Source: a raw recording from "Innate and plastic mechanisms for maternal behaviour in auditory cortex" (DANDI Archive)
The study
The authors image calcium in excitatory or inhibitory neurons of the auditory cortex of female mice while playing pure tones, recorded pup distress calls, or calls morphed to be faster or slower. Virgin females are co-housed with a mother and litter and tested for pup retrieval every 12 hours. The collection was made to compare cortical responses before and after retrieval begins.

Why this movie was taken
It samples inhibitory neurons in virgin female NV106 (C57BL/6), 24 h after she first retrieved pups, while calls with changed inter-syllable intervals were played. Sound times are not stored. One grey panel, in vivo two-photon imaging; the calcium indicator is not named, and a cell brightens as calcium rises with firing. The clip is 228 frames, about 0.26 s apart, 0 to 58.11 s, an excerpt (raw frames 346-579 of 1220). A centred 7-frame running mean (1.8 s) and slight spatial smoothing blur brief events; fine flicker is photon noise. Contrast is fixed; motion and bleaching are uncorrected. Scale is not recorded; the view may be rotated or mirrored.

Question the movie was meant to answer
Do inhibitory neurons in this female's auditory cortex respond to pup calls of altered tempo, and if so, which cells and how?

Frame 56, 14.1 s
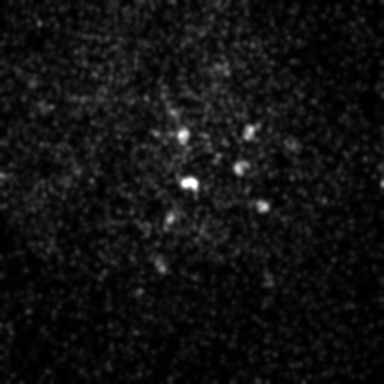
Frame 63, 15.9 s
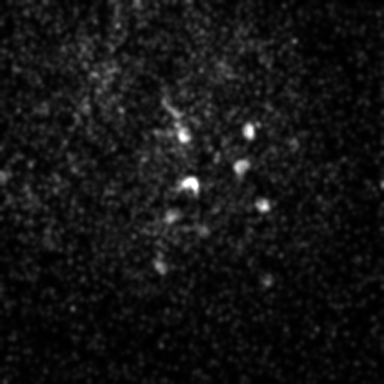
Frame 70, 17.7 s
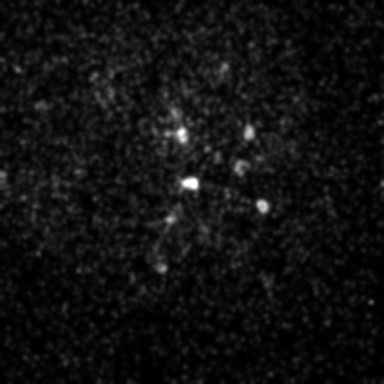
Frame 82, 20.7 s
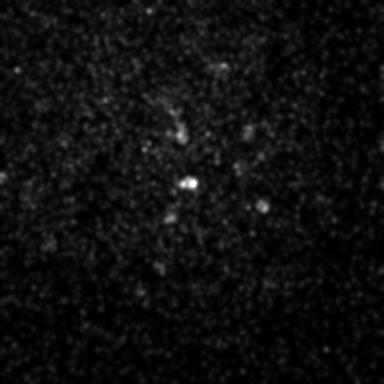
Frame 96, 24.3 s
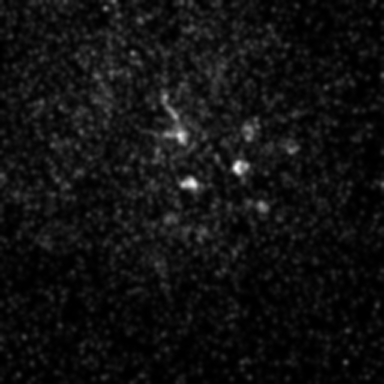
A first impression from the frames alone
Inhibitory processes and a few somata rise together about every 10 s. Seen: after the early long episode, the diffuse signal peaks near 15.5, 25, 37, 46 and 56.5 s. The ring cell rises in each episode, and the side soma rises in several. The wedge-shaped cell does not follow. The notes report that other recordings share a 40-frame cycle, two of them from this female's sessions and one from a second female. Inference: a rhythm that keeps the same frame count across sessions fits trial-locked drive (sound, or arousal and movement at each trial) better than a free-running rhythm. Under five cycles after the first episode, and intervals that appear to range from about 9 to 12 s, leave this open.

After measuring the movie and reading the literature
Inhibitory processes brighten on a repeating 40-frame cycle
In four of six recordings, three from one mouse and one from a second, diffuse signal from inhibitory neurons in auditory cortex brightens near the same point of a 40-frame (10 s) cycle, which suggests the repeated sound trials set the pace, although sound times are not stored.

Do inhibitory processes in NV106's auditory cortex brighten together about every 10 s, and do trials set the pace? Sound times, running and pupil are not stored, so the direct tests cannot be run. Axial motion is not excluded.

The observation holds. Five diffuse peaks follow the first long episode, at about 15.6, 25.1, 37.1, 46.1 and 56.3 s, each rising 7-16%. The ring cell follows closely from raw frame 400 (r 0.74; p = 0.003), but with the early block included its locking is p = 0.058. The side soma follows in 3 of 5 trials; wedge and bipolar cells do not. Across 14 somata, 3 reach p <= 0.05 and none survives correction, so "a few somata" is the most that can be said. The 14 somata together account for 75% of the upper-left process signal and the remainder is not significantly locked (p = 0.095), so an independent process signal is not shown.

Intervals of 9-12 s cannot separate a trial clock from a rhythm; phase can. Folded at 40 raw frames, 5 of 6 movies have their best window at frames 1-4 (p = 0.006; p = 0.015 for the other five at the main clip's offset). Scanned from 30 to 52, excess is highest at 40 in 4 of 4 locked movies. In 679, 5 of 5 trials half-rise at frame 0 or 1; in NV47 before retrieval, 3 of 5 trials respond strongly at frame 2. Locking repeats in 3 of 5 other movies: NV106 3 of 3 with this clip, NV47 1 of 2, NV25 0 of 1. Against this, unwindowed events fall in the expected phase in only 24 of 48 (about 16 expected), and without NV106 the common-offset test fails (p = 0.30). The claim is therefore firm for NV106 and suggestive for NV47.

Could processing have made it? The 7-frame mean blurs and delays nothing by 40 frames, and the rotation null uses the same smoothed data. Excerpting limits each clip to 4-5 blocks. Lateral motion is not locked. Image similarity is locked in this clip (p = 0.013) but not in the repeats, with the opposite sign in 1057; brightness alone could do this.

Trial-locked drive is the best account; auditory response against sound-evoked movement is untested, and sounds are known to evoke small movements that drive cortex. The nearest paper opened, PMC8387235, reports pup-call-evoked bulk signals in virgins. The source paper was not readable; its abstract already treats inhibitory call responses. What is left is a shared 40-frame phase, useful for recovering probable trial times, and ordinary in kind.

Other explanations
1. Sound-evoked arousal or movement (about 30%). For: shared signal, peaks 4-14 frames into the cycle (smoothing and indicator inflate this); frame-to-frame displacement is locked in 678 (p = 0.003). Against: displacement not locked in 3 of 4 (681 p = 0.79, 679 p = 0.41, 1057 p = 0.61). Can coexist with an auditory response.
2. Free-running rhythm (about 8%). For: 9-12 s intervals, off-cycle events, no locking in 2 of 6 movies. Against: common phase in raw frame number across separate recordings.
3. Axial motion at trials (about 5%), not excluded. For: image similarity locked in the main clip (p = 0.013). Against: not locked in 678, 679 or 1057 at 0.05 (p = 0.15, 0.53, 0.058), and its sign reverses in 1057 (r = -0.72); wedge and bipolar cells do not follow.
4. Acquisition artefact (under 2%). Against: varies by trial and cell; main dark borders not locked. For: right dark border is locked in 678 and 679 (p = 0.017, 0.020, about 2.5%), most simply scattered tissue light.
5. Soma glow spreading into the processes rather than a process signal of its own (open): 75% of the upper-left variance is shared with somata.
6. Chance: p = 0.002 in the clip; the 40-frame hypothesis came from the reader's notes, which cite the same dataset, so the replication is not fully independent.

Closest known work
- Nearest opened: PMC8387235 (passages). Same: pup-call-evoked bulk calcium signal in auditory cortex of co-housed virgins, lower 24 h after retrieval onset. Differs: wild-type fibre photometry; no inhibitory labelling or single cells in the passages read. Left as new here: only the diffuse inhibitory-population signal sharing a 40-frame phase across recordings.
- PMC10345144 (opened, passages): sound-evoked two-photon and wide-field responses of PV, SOM and VIP neurons in mouse A1. Same kind of inhibitory response; different sounds; neuropil removed.
- PMC9905016 (opened, passages): sounds evoke stereotyped small movements that predict visual cortex activity. Bears on the arousal rival.
- PMC13326863 (opened, passages): sound-evoked versus spontaneous whisking in auditory cortex excitatory cells. Same rival.
- PMC7677212 (source study): not opened; record's abstract only.
- PMC4460767, PMC6751373, PMC13431271: search results only.

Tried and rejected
- Registration failed on a library argument; replaced in a check.
- Sinusoid R2 under-rates sharp transients (0.21 in 1057), so block rotation was added.
- Half-rise times in a check used a window of -5 to 16 frames, which favours early phases; the unwindowed list in a check is weaker (24 of 48).
- Dark-border control invalid in NV25 and NV47, where the darkest area holds tissue (r 0.80-0.85).
- Image similarity is a poor focus test because brightness changes it.
- Tempo tuning untestable: call order and sound times missing. The unaveraged 1220 frames were not available.

